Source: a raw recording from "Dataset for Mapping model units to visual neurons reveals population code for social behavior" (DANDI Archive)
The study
The authors ask how the lobula columnar (LC) visual neuron types of Drosophila, which carry signals from the optic lobe to the central brain, together encode the sight of a female and guide male courtship. They combine silencing of LC types, a neural-network model and calcium imaging.

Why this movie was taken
It is one of many recordings made to measure visual responses of five LC types (LC6, LC11, LC12, LC15, LC17); the file does not say which type this is. A 4-7-day-old male is head-fixed on an air-supported ball, with a screen on his right showing moving spots and an animated female; stimulus times are not recorded. The tissue is an optic glomerulus of the right hemisphere, the massed axon terminals of one LC type, expressing GCaMP6f (brighter when calcium rises). Single-plane two-photon imaging. Left: fluorescence. Right: smoothed rise above each pixel's 25th percentile in this clip, black to white. 200 frames, about 0.3 s apart, 0-59.7 s, an excerpt from late in the session; 15 raw frames averaged per frame, so fast changes are blurred. Sideways motion is corrected; depth motion and bleaching are not. Speckle is photon noise. Scale and orientation unknown. The clip was not chosen for its content and may be uneventful.

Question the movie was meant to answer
Does calcium in the LC axon terminals change during the visual session, and if so when, where in the glomerulus and by how much?

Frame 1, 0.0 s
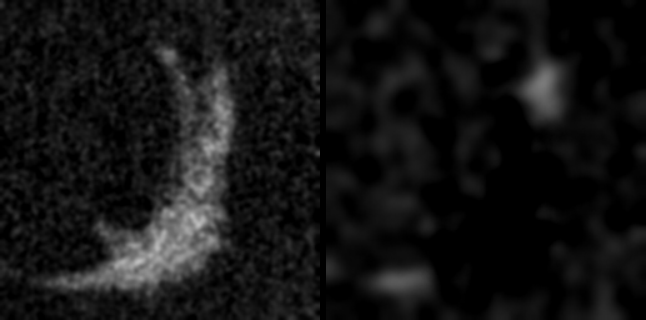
The crescent is an optic glomerulus, where axons of one LC type converge. Each LC neuron collects input through dendrites over a small patch of the lobula, computes a visual feature such as a small moving object or a looming edge, and sends an axon here to synapse onto central-brain neurons. Spikes or graded depolarisation open voltage-gated calcium channels in the terminals, and the calcium that drives transmitter release also brightens GCaMP6f. In many LC types the retinal map is largely lost in the glomerulus, so activity tends to spread through the terminal mass rather than mark the object's position. The experiment asks whether spots or a fictive female drive this output.

At this moment most terminals are probably near rest. GCaMP6f outlines the thick bend, the forked arm and the tapering end, but this baseline brightness mostly reflects how much axon and indicator lies in the plane. The rise map is black through the bend and most of the arm, placing them at or near their lowest quarter for this clip. Only one prong of the fork and the tapering end sit modestly higher. That could be local calcium, but both are thin margins where a slight depth shift would also change brightness.

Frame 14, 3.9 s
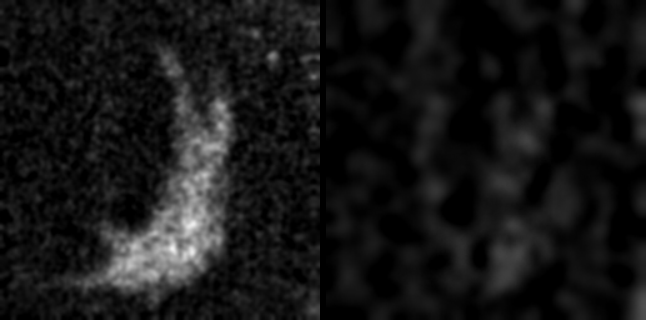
The terminals stay near rest, and the early local signal was probably a change of plane rather than calcium entry. Between 0.6 and 1.2 s the rise in the outer prong and the tapering end drops away. At the same step the prong's tip and the taper shorten, and small bright spots appear outside the glomerulus beyond the fork, still present at 3.9 s. Calcium clearance from terminals would dim GCaMP6f, but it would not by itself bring in separate structures at that moment. A small depth shift of the brain, perhaps from the fly moving, explains all three, which strengthens the earlier caution about these margins.

After that, the arm and bend show only weak, shifting patches no larger than the frame-to-frame flicker, including the faint ones at 3.9 s. No shared rise runs through the terminal mass, so this LC population shows no detectable visual response yet. Without stimulus times, that could mean nothing effective was on screen, or that any response was too small to detect.

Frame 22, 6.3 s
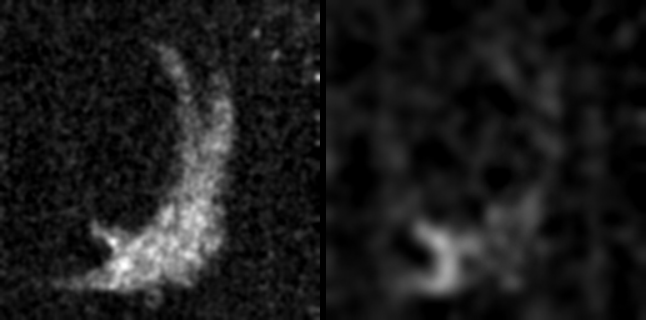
The first clear rise of the clip is local: between 5.4 and 6.0 s, terminals where the bend meets the tapering end brighten, and they are brighter still at 6.3 s. The rise forms a curved band from the small spur on the inner margin to the opposite edge, while the bend beside it rises only weakly and the arm barely at all. Calcium entering a subset of axons could do this, if they were driven harder than their neighbours or were simply the ones in the plane.

A change of plane is at least as likely. The spur becomes longer and sharper, the fork looks deeper from 5.4 s, and the bright spot outside the glomerulus fades by 6.0 s. Calcium could reveal a dim spur, but would not easily alter all three. The rise therefore probably includes a depth shift, perhaps with some calcium, and is not yet secure evidence of a visual response.

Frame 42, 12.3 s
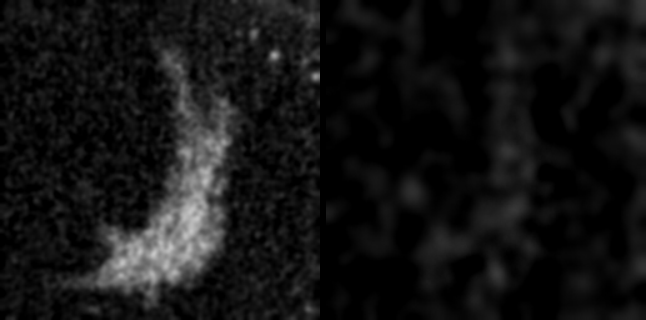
The terminals now give their best candidate so far for a calcium response. The earlier rise beside the spur first grows, peaking at 6.6 s with the spur drawn out and the upper arm slightly dimmed, which supports a change of plane as part of its cause; by 8.4 s it has gone. From 9.0 to 9.3 s, terminals at the inner margin near the spur's base brighten, with weaker beaded patches through the bend and along the arm's outer edge. The rise then holds as a plateau, highest at about 10.8 s, when the spur's base is nearly 50% above rest and the glomerulus as a whole nearly 20%. It is still raised at 11.4 s and almost gone by 12.3 s.

The spots outside the fork persist throughout, the outline changes little, and bend, arm and spur's base rise together, so a change of plane explains this less well than the previous rise. Calcium probably entered many terminals, most strongly in one subset. A plateau of about 2.5 s outlasts GCaMP6f's decay after brief activity and would need sustained or repeated drive. Slight changes in the spur at 11.4 s suggest some brain movement, so fine detail of the pattern should be read with care. Whether a visual stimulus was responsible remains unknown.

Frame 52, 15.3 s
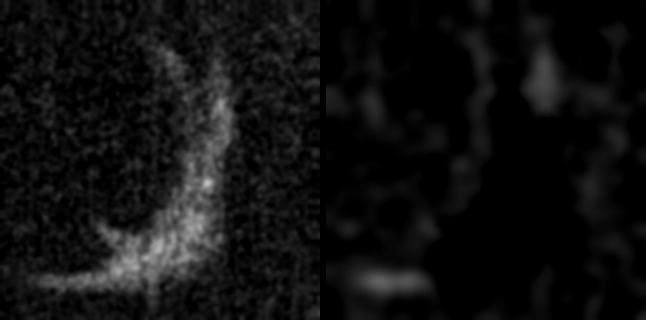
The glomerulus is probably moving through the imaging plane here, not sending a new visual signal. The terminals show only weak, shifting patches until 13.8 s. At 14.1 s a first small step raises the taper and outer prong and darkens the arm, and it partly reverses by 14.4 s. From 14.7 s the change returns and grows as most of the bend and arm fall to baseline or below. At 15.3 s the taper is longer and brighter, the outer prong extends further, the arm has thinned and dimmed, and the spots outside the fork have disappeared.

Calcium entry into a few axons, with reduced tonic activity elsewhere, could produce opposite brightness changes. It would not readily remove the separate spots or reshape both ends together. The pattern resembles 0.0 s, when the same margins were raised and the spots absent, so the brain may be returning towards that depth. Any calcium drop in the bend cannot be separated from axons leaving the plane, so this interval gives no secure evidence of either excitation or inhibition.

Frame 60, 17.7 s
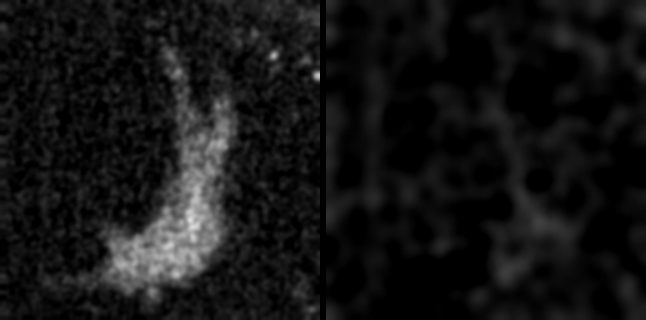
The terminals return to near rest as the glomerulus appears to settle back to its usual depth, which strengthens the view that the previous change was movement rather than signalling. The outer prong and taper are still raised at 15.6 s. By 16.2 s both rises have largely faded, the spots outside the fork are back in their former places, and the bend and arm have filled out and recovered from below baseline. Calcium clearance could dim the prong and taper, but would not bring back separate spots or refill the bend at the same step. The shift was therefore a brief excursion of about 2 s, perhaps caused by a proboscis or body movement pulling on the brain.

From 16.8 s only weak, shifting patches remain. The faint streak from arm to bend at 17.7 s is no larger than this flicker, so these LC axons show no detectable response now, and the rise around 10 s remains the best candidate.

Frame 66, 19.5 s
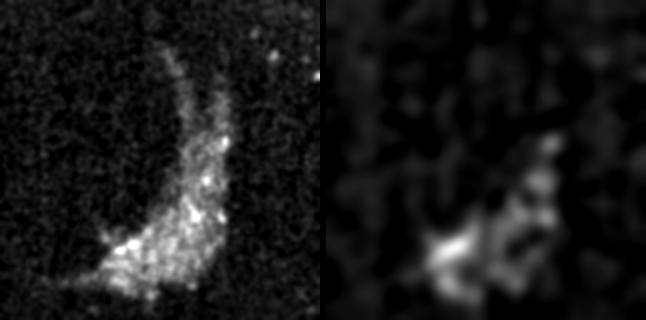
The LC terminals are probably taking up calcium again, already about as strongly as near 10.8 s. They stay near rest until 18.6 s. At 18.9 s a faint band appears along the inner margin at the spur's base; it strengthens at 19.2 s as weaker patches join in the bend and lower arm. By 19.5 s the spur's base is about 50% above rest and several small puncta stand out through the bend and along the arm's outer edge. These puncta are probably synaptic swellings of the more active axons.

The spots outside the fork stay put and the taper barely changes, unlike during the 15 s movement. The forked prongs do look thinner at 19.5 s, so a small depth shift may exaggerate the patchiness. Not only the focus but the beads along bend and arm fall on the same places as in the 10 s rise, which strengthens both as calcium and suggests that one subset of axons is repeatedly driven. A climb over about 0.6 s, still under way, suggests continuing input, perhaps visual, though stimulus timing is unknown.

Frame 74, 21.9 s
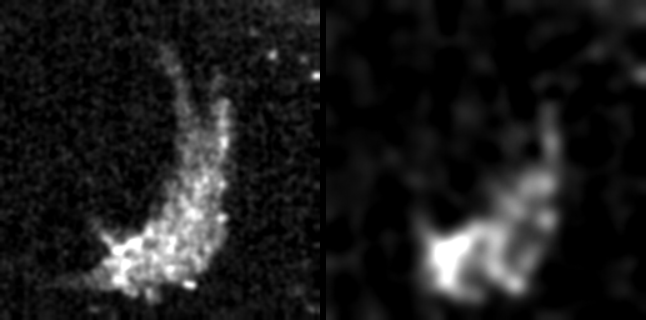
The LC terminals probably fire two linked bouts of calcium entry, and the second is the stronger. The first peaks at 19.8 s, with the spur's base about 60% above rest. It falls by more than half there by 20.7 s but does not clear, because the bend and lower arm are still well above rest. A fall over about 0.6 to 0.9 s fits calcium clearance and GCaMP6f decay as drive weakens. The same focus revives at 21.0 s, before recovery is complete. By 21.6-21.9 s the rise fills the region from spur to opposite edge, about 75% above rest at the spur's base and a third above rest in the bend, with beaded activity along the arm's outer edge, perhaps because more axons are recruited or each is driven harder.

The main spots beyond the fork stay at full brightness and bend and spur rise together, so calcium explains both bouts much better than displacement. The spur sharpens and the prongs change a little, so a small shift may still add to the spur's own outline. The band at 6 s overlaps this focus and may have held more calcium than I allowed. Paired bouts could reflect repeated object motion, but stimulus timing is unknown.

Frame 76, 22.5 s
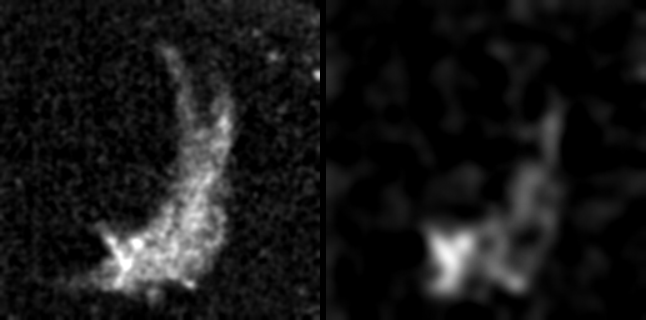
The second bout is weakening: calcium entry into the LC terminals has slowed, and extrusion and buffering are bringing calcium back down. The rise shrinks slightly by 22.2 s, then falls more steeply by 22.5 s, when the bend and lower arm have lost roughly 40% of their peak rise and the puncta stand out less. They are not yet at rest, remaining about a fifth brighter than in the quiet state. A fall over about 0.6 s resembles the end of the first bout and fits GCaMP6f decay once drive weakens.

The terminals at the spur's base remain the most raised, still more than 50% above rest. They may simply have started from a higher peak, or still be receiving some input. By 22.5 s the spur is a sharp process joining a second short branch in a Y, the outer prong has changed shape, and the main spot beyond the fork is a little dimmer. Neurites shifting slightly in depth may therefore sharpen the Y, but with the bend still bright and the spots still present, most of this residue is probably calcium.

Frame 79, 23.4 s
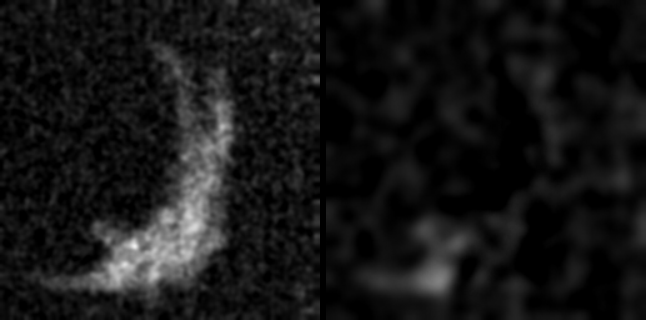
The second calcium bout ends here, but movement of the brain hides its last phase. The fall seen at 22.5 s first pauses: at 22.8 s the terminals at the spur's base are still strongly raised and a patch beside them in the bend brightens, so some axons probably received a little more drive. By 23.1 s the Y has lost roughly half its rise and the bend has weakened too, while the spots outside the fork remain. Calcium clearance and GCaMP6f decay fit this step, suggesting that the Y was at least partly active terminals, although its blurring leaves room for a small shift.

At 23.4 s the cause probably changes. The taper lengthens and brightens, the outside spots nearly vanish, and the arm falls to baseline, much as during the 15 s excursion. The glomerulus has probably shifted in depth again, so the faint rise at the taper is not secure evidence of new calcium entry, and how completely the terminals have recovered cannot be judged.

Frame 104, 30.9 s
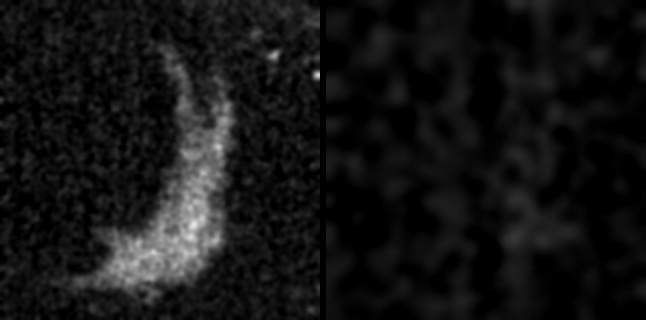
The glomerulus rocks through the imaging plane again, then settles, and a small group of terminals may take up calcium. By 24.6 s the taper has dimmed and the arm has partly recovered, but at 25.8 s the outer prong and taper rise while the arm and bend drop below baseline and the outside spots vanish. This repeats the 15 s pattern, so a recurrent body movement probably tugs on the brain. By 27.0 s the spots are back, more of them than before, and the outer prong is shorter, which suggests a slight overshoot in depth.

At 29.7 s terminals where the bend meets the arm brighten, with a weaker patch further up the arm, and by 30.9 s they are near rest. The outside spots and outline barely change, so brief calcium entry is plausible. The focus lies away from the spur's base, perhaps because different axons were driven, but it is weak and brief, so movement or noise remains possible.

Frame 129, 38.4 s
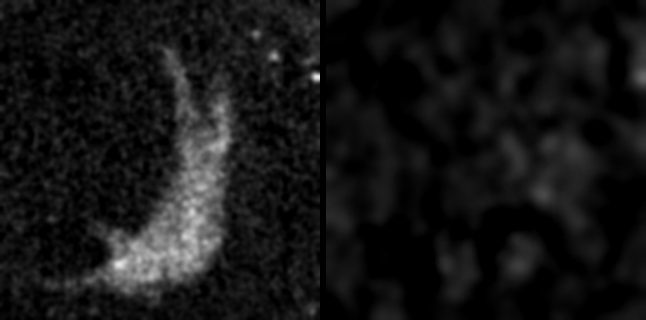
The LC terminals probably show one weak, shared calcium rise before movement takes over again. They are near rest until 32.4 s, but from 32.7 to 33.6 s patches brighten together through the bend, up the arm and at the spur's base, by about 10 to 15%, while the overall outline holds. The faint pattern partly repeats that of the 10 s and 20 s bouts, which suggests modest drive to the same axons rather than to a new set. The spots outside the fork also brighten slightly, so a small depth shift could contribute, though not of the kind seen in the excursions.

By 34.2-34.5 s the rise is gone, before the plane changes, which fits calcium clearance. The glomerulus then makes two large excursions of similar size, peaking at 35.1 s and 37.2 s: each time the outer prong and taper rise while the bend and arm drop below baseline and the outside spots dim. Between them it returns, and at 36.3 s terminals in the bend briefly look brighter, too brief and too close to movement to read. This recurrence supports body movement over opposing neural signals. By 38.4 s the spots and arm have recovered, leaving only weak patches and no secure visual response.

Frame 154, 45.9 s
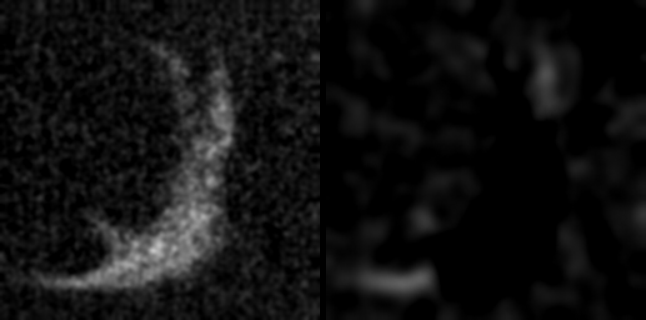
The LC terminals stay near rest for about 6 s, then the glomerulus is carried out of its usual plane again. From 38.4 to 44.7 s the outline and the spots beyond the fork largely hold, so depth is fairly stable, yet the rise map shows only weak patches that change place. The faint patches in the bend at 43.5 and 44.7 s are little above this flicker, and the spur's base does not repeat its 20 s bouts. This stable stretch therefore argues against strong, sustained drive to these axons, although a very brief response could fall between the sampled moments.

By 45.9 s the taper and outer prong have brightened and lengthened, the arm has thinned, the bend has dropped below baseline and the outside spots have gone. This matches the earlier excursions. Their uneven spacing fits occasional body or proboscis movements better than a regular pulsation, but the fly's behaviour is not visible. Neither the local rise nor the broad drop is secure evidence of calcium change.

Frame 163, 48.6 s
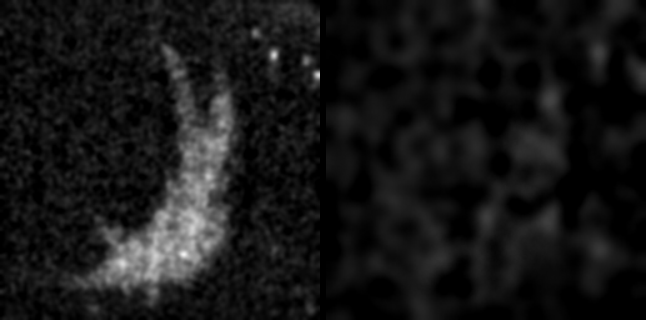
The glomerulus is probably pulled out of the imaging plane twice in quick succession, with no clear calcium signal from its terminals. By 46.2 s it has partly returned: the bend and arm refill, and the spots beyond the fork faintly reappear. By 47.4 s it has moved out again, and at 47.7 s the outer prong is at its brightest of this interval while the arm and bend sit below baseline and the spots are gone. By 48.6 s the spots are clearly back, the taper has shortened and the arm is full.

Through the half-returned state at 46.2-46.8 s, the prong, taper, arm and spots all take intermediate values together. One depth displacement explains this more simply than opposing calcium changes in separate axons. In other head-fixed flies, proboscis extensions or other body movements shift the brain, and a bout of two is plausible here. The faint arm patches at 48.6 s match the background flicker, so these LC axons look near rest, though a modest response during the excursions would have been hidden.

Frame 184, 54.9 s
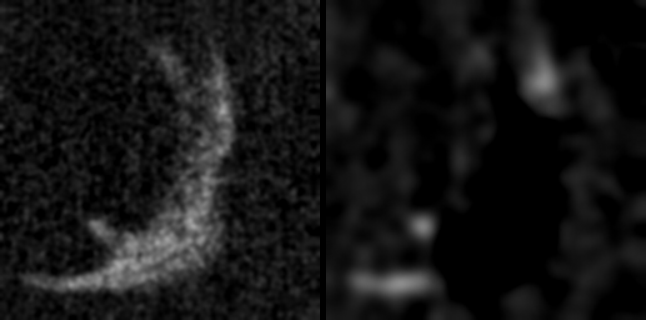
The LC terminals stay near rest for about 5 s, then the brain probably moves again, in one of the largest excursions of the clip. From 48.6 to 52.8 s the outline and the main spot beyond the fork hold while only weak patches change place, so no strong, sustained drive reaches these axons. The slightly clearer patches in the bend at 54.0 s barely exceed that flicker and are not a secure response.

By 54.9 s the taper is long and sharp, the outer prong is raised, the arm is thin, the bend and arm are below baseline and the outside spots are gone. The spur's tip now stands out too, which shows that displacement alone can probably brighten this process. That weakens the spur's sharpening near 22 s as evidence of calcium. The 20 s bouts themselves remain plausible, because they raised the spur's base and bend together, whereas here the bend falls.

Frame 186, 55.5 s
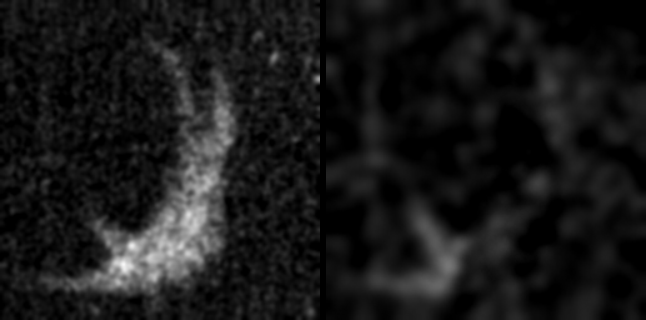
The glomerulus is moving back towards its usual depth, and the rise at the spur is probably mostly axons crossing the plane, perhaps with some calcium. At 55.2 s the spur's tip and outer prong are still raised and the bend is below baseline, but the dark zone is shrinking and the taper's rise has spread towards the bend. By 55.5 s the bend has refilled, the prong's rise has faded and the spots beyond the fork are back, so this excursion lasted only briefly after 54.9 s.

Meanwhile the brightening shifts from the spur's tip to its shaft and base, forming a Y with a short side branch. A slanted process passing through the plane would do this. Calcium entering at the base could contribute, since terminals there now look brightest, but the bend shows only weak patches. The Y near 22.5 s differs: the base was then about twice as strongly raised, the bend and arm were bright with it, and no excursion had just passed, so that one still reads mainly as active terminals.

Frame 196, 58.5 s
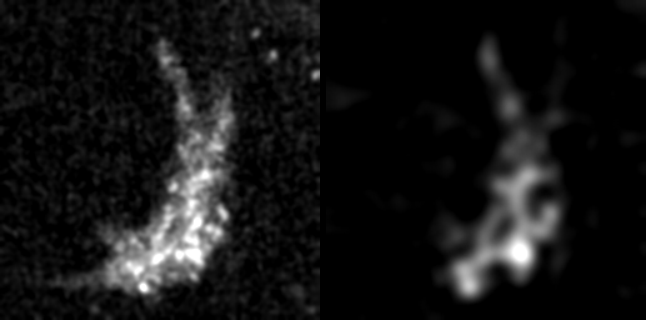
The LC terminals now show the clearest calcium response of the clip, with many axons driven almost together. The spur's rise fades by 56.1 s, supporting movement as its main cause, and the glomerulus rests until 58.2 s. Within the next 0.3 s bright puncta fill the bend and lower arm, which rise by about a third, and the inner prong brightens as well. The spots beyond the fork stay put, the taper does not lengthen and the bend brightens instead of falling, so a depth excursion explains this poorly.

The puncta are probably presynaptic swellings where calcium channels have opened. The gaps may hold less active axons or unlabelled partner neurites. The strongest focus lies within the bend and the spur barely rises, so these are largely different terminals from those of the 10 s and 20 s bouts, perhaps axons that watch another part of visual space.

Such a fast onset suggests a strong shared input. From 58.2 s the dark tissue around the glomerulus also begins to dim evenly, which calcium in these axons cannot cause. It is probably stray light from the screen falling, the first hint of a change in the visual scene, and it comes at or just before the response. That makes a visual cause more plausible, though a detector change cannot be excluded. Because the loss also subtracts from the glomerulus, the rise is larger than the map shows.

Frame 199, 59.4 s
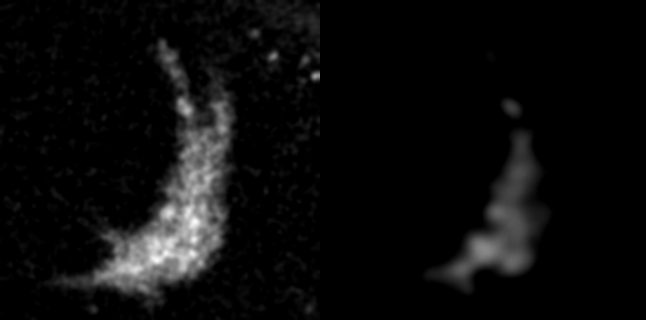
The LC terminals reach the peak of the calcium bout, then calcium falls only part of the way. At 58.8 s the rise strengthens through the bend and lower arm to 50-60% above rest, about 47% for the glomerulus as a whole, the largest of the clip. By 59.1 s the rise has dropped by about a third, and by 59.4 s by nearly half, yet the main puncta at first stay in place. Sites that brighten and dim without moving, while the main spots beyond the fork persist, favour calcium entry and partial clearance over displacement.

The background around the glomerulus goes on dimming until about 59.1 s, probably as stray screen light falls, and the loss takes as much again from the glomerulus. The apparent steep collapse is therefore exaggerated: allowing for it, the terminals are still about a quarter above rest at 59.4 s. By then the puncta have blended into a smoother rise across bend and arm, as if the most strongly driven swellings have recovered while calcium lingers across many axons.

The band below the spur's base may look like that of the 20 s bouts, but the active terminals lie deeper in the bend and overlap them little, so a different subset of axons seems to be driven. A visual cause is plausible, given the simultaneous change in light, but not shown.

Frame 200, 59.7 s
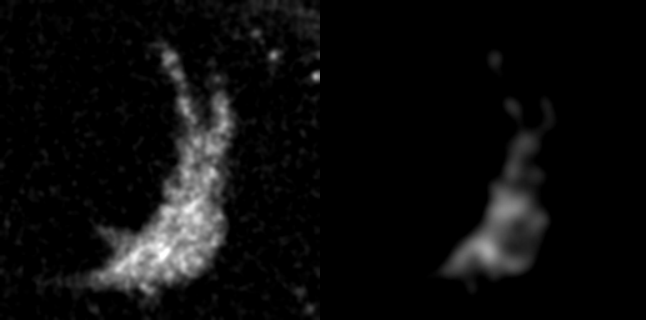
The LC terminals remain moderately active as the clip ends, with calcium neither clearing nor clearly rising again. Against the dimmed background, the glomerulus is still nearly 30% brighter than at rest at 59.7 s, and the change since 59.4 s is no larger than ordinary variation between frames. The apparent new strengthening where the bend meets the arm and beside the spur's base is therefore not secure evidence of a second bout.

The persistence matters more. If drive had stopped, GCaMP6f, which decays at roughly 1-5 per second at 20 °C [PMC5138832], should have lost at least a quarter of its rise in this interval, so some axons probably still receive input. The rise is smoother than at 58.8 s and extends through bend, arm and prongs, which suggests modest drive spread over many terminals instead of the punctate burst. The main spots beyond the fork persist, so displacement explains little.

The surroundings also stay dim, as they would if the screen were still showing the darker scene. Sustained terminal calcium through that period fits a visual response, but the stimulus itself is unrecorded. The bouts near 20 s and from 58.5 s remain the best evidence of calcium entry here.

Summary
LC neurons compute visual features in the lobula, and their axons converge in this glomerulus. Depolarisation there opens calcium channels, driving transmitter release and brightening GCaMP6f. For most of the minute the terminals stayed near rest, as at 17.7 s. Calcium probably rose for about 2.5 s near 10 s, then in two linked bouts at about 19-20.5 s and 21-23 s, all strongest at the spur's base with beads through the bend and arm. A weak rise near 33 s partly repeats that pattern. The largest bout began between 58.2 and 58.5 s, peaked at 58.8 s with puncta filling the bend and lower arm, fell by nearly half by 59.4 s, and was still raised when the clip ended. Rises near 6 and 30 s are uncertain.

Between these, the glomerulus repeatedly moved through the imaging plane, near 0, 15, 23.4, 25.8, 35, 37, 46-48 and 55 s. The taper and outer prong then brightened, the bend and arm dimmed, and the spots beyond the fork faded. One displacement explains this better than opposing calcium changes.

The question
Partly answered. Terminal calcium probably changes near 10 s, near 20 s and from 58.5 s. The best frames are 10.8, 19.8, 21.9 and 58.8 s. Averaged over the glomerulus the rise above rest is roughly 18, 20, 30-34 and 47%; at the spur's base it is about 48, 59, 74 and 41%. Quiet frames vary by about 2%. These are single-plane estimates, and depth shifts change brightness: frames at 0.0, 35.1 and 54.9 s show how movement mimics local rises.

From 58.2 to 59.1 s the background around the glomerulus dims evenly, probably as stray screen light falls, so the rise map understates the last bout. Similar drops occur in several other recordings of this dataset, where some, but not all, come with a rise. This makes a visual cause plausible for the last bout only. Without stimulus times, no bout can be called visual.

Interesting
1. The 10 s and 20 s bouts use nearly the same set of terminals, while the 58 s bout uses a different, hardly overlapping set. Different axons may have seen objects in different parts of the visual field. Among the study's five types, LC6 is reported to keep coarse retinotopy in its glomerulus, although most LC types show little or none [PMC9849133]. Confidence is moderate that the sets differ, low about why. Test with spots at mapped positions and volumetric imaging.

2. The last response begins as the background light starts to fall and is still present 1 s later while it stays low. The axons may respond to a darkening or to an object that appears with it. Confidence is low with one event here. Test by recording screen light with a photodiode and aligning many repeats.

3. The glomerulus makes recurrent excursions of up to a few seconds, sometimes in quick succession. Proboscis or other body movements could pull on the brain. I am fairly confident of displacement, but not of its cause. Filming the fly and immobilising the proboscis would test this; a calcium-independent red marker would show whether LC calcium also changes during the movements.

